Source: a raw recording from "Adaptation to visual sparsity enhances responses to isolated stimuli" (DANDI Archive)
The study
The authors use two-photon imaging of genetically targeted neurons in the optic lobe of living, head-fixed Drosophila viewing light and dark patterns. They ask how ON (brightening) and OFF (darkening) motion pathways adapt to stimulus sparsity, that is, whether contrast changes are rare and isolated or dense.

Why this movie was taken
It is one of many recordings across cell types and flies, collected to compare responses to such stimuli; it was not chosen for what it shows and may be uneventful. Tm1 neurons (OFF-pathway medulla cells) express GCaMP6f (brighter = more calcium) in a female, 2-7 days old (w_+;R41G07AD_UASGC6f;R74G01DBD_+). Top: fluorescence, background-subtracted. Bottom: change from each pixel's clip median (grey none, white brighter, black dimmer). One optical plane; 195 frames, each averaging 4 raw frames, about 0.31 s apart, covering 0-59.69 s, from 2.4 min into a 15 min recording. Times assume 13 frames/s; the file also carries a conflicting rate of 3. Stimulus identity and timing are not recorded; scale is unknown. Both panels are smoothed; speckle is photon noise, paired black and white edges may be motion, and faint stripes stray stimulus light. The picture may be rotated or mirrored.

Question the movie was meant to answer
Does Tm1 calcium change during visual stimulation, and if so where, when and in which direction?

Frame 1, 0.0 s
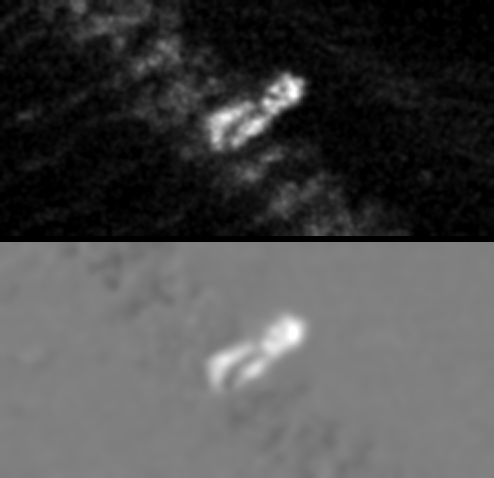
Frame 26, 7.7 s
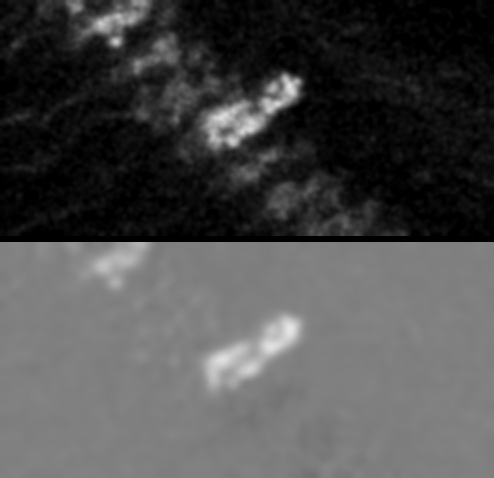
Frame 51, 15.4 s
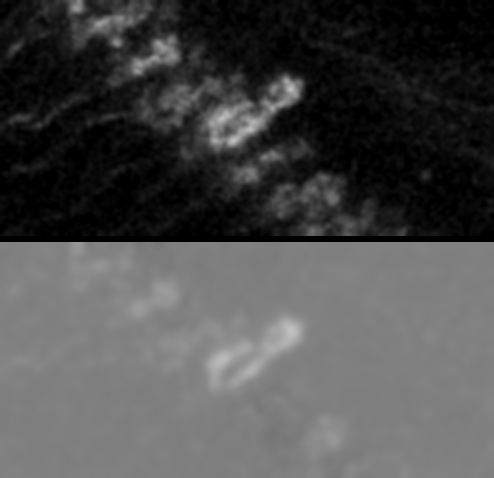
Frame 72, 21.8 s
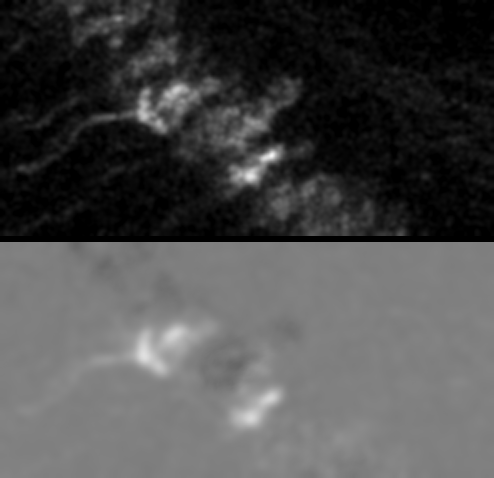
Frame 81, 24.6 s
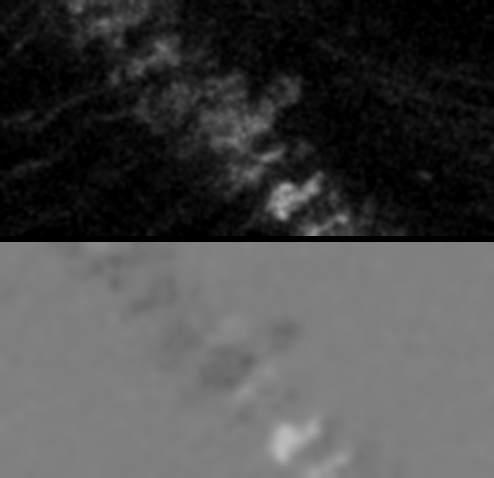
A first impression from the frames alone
One column holds calcium high for most of 20 s while its neighbours give brief pulses. Seen: the central column is brilliant from the first frame to about 13 s, nearly clears at 15.1 s, rebuilds by 16.9 s and fades after 18.5 s. Pulses elsewhere usually last about a second; the longest, beside the centre, lasts about two. Known: Tm1 is usually described as fairly transient to darkening, and GCaMP6f decays in a fraction of a second, so calcium must keep entering. Inference: repeated or sustained darkening of this patch, an intrinsic depolarised state, or a different cell type labelled by chance. Fast clearance at 15.1 s and later responses argue against a dying cell. The absolute duration depends on the disputed time base, but the contrast with other columns does not.

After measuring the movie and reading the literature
One long-bright column runs opposite to its neighbours
In one recording from a fly's visual system, one oddly shaped cell among those meant to respond to darkening stayed bright for about 20 seconds, and its tip dimmed when its neighbours brightened, perhaps because it is a different, light-preferring kind of cell labelled by chance.

Three tests would decide what this cell is: its response to light and dark flashes, the stimulus log, and a stack showing its shape. None can be run on this file. What follows is one cell in one fly.

Tm1 neurons report darkening, and most columns here do so with brief pulses. One column does not. From the first frame its two prongs and end bulb are bright, staying more than 50% above floor for 21-23 s. Half-maximum duration is 14.5 s against 2.2 and 3.4 s at most in two other Tm1 movies. With the looser threshold some low-floor regions also last 9-16 s. At 15 s the column does not nearly clear: the prongs keep about half and the bulb a third of their rise.

The more telling feature was missed. The bulb runs opposite to its neighbours. Frame-to-frame correlation with them is -0.68 in the first 20 s and -0.67 at 23-60 s, negative for 7 of 7 neighbours, which correlate positively with each other. The bulb falls in 26 of the 29 largest neighbour rises. Inverted blocks number 5 of 94 here, all in the bulb, and 0 of 191 in two other Tm1 movies. The prongs are less clear: weakly inverted during the plateau, not afterwards.

Averaging four raw frames and smoothing can blur timing and mix adjacent cells but cannot create opposite signs. Background subtraction involves tens of units against swings of hundreds and would move all columns together. One minute was excerpted, so onset and recurrence are unknown. A single plane cannot exclude small axial movement, though lateral position and the bulb's pattern are stable. The time base is disputed; ratios and signs do not depend on it.

The simplest account, about 55%, is that the Tm1 driver by chance labelled one light-preferring columnar cell lying over an ordinary Tm1. Several such types have arbours at two levels (a check for Tm3; otherwise established knowledge), and Mi1, C2 and C3 hold a plateau while light is on (the nearest known result). Off-target expression is common in such lines, and Tm1 gave no response to bright bars in an earlier study. Light preference is an inference from assuming OFF-driven neighbours. A stray-light gauge, ambiguous because of out-of-focus fluorescence, rose with the neighbours and so, if anything, spoke against that assumption; sparse stimuli can also excite both pathways. A true Tm1 under surround inhibition, or one viewing a separately stimulated patch, remains possible.

The source paper could not be read beyond its abstract. What is left as new is small: one probable contaminating cell, worth excluding before averaging this recording as Tm1.

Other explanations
1. An ordinary Tm1 whose patch was dark or repeatedly darkened while its neighbours were driven differently. About 20%. For: neighbouring columns view different points, and the stimulus is unknown. Against: the tuft stays opposite to all seven neighbours after the plateau (r=-0.67 at 23-60 s), while neighbours correlate positively with each other.
2. A true Tm1 with an intrinsic sustained or inverted state, or strong surround inhibition. About 15%. For: same driver, same row of columns; surround inhibition gives opposite sign; prongs and tuft differ in sign after 23 s, as a compartment difference could. Against: unusual shape; no counterpart among two other Tm1 movies. Limited searches gave no known bistable Tm1.
3. Off-target OFF or luminance cell, for example a sustained lamina terminal. About 7%. For: L3 and L1 have sustained components. Against: those rise in the dark, so under common drive they should move with OFF neighbours.
4. Focus shift, damage or display artefact. About 3%. Against: stable position and pattern, recovery and later rises. Small axial movement cannot be excluded in one plane, but would have to raise all neighbours and lower only the tuft repeatedly in both epochs.

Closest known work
Nearest: PMC13211874 (opened): Mi1, C2 and C3 with GCaMP6f show an ON transient then a sustained plateau, back to baseline at light offset. Same: sustained columnar calcium, if the cell here is ON. Differs: identified cells, known full-field flashes. Left as new: only that one such-looking cell turns up in a Tm1-labelled recording.
PMC11759409 (opened): many split-GAL4 lines retain off-target expression. Same: the proposed cause. Differs: the Tm1 hemidrivers did not appear in the passages returned.
PMC8371135 (opened): Tm1 with GCaMP6f has an OFF receptive field and no response to ON bars; Tm9 is sustained to OFF. Differs: no plateau or inverted cell in the passages read; axon terminals imaged.
PMC8967382 (opened): L3 sustained to OFF, L1 transient plus sustained, L2 transient. Differs: sign and cell type.
PMC10882054 (opened): Tm9 varies functionally between columns; other Tm types less heterogeneous in wiring. Differs: Tm9, wiring study.
PMC5435463 (opened): Tm3 collaterals in M1 and M5; anatomy only.

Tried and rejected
Block-wise correlation after a 10 s high-pass over the whole clip: too blunt, lowest block here only -0.21, so it missed the visible case; replaced by frame differences, which find it. Residual dark-area signal as a stray-light gauge: +0.50 with neighbours and -0.32 with tuft. Taken as stray light, this would have the neighbours rising with brightness, against an OFF reading of them; out-of-focus fluorescence explains it as well, so polarity cannot be read from it. Run length above dF/F 0.5: unreliable where the floor is low. Tracing a private neurite or axon: faint lines only. L5 movie as a shape reference: single cells not resolved. First script failed on a missing module; the last two searches were refused.

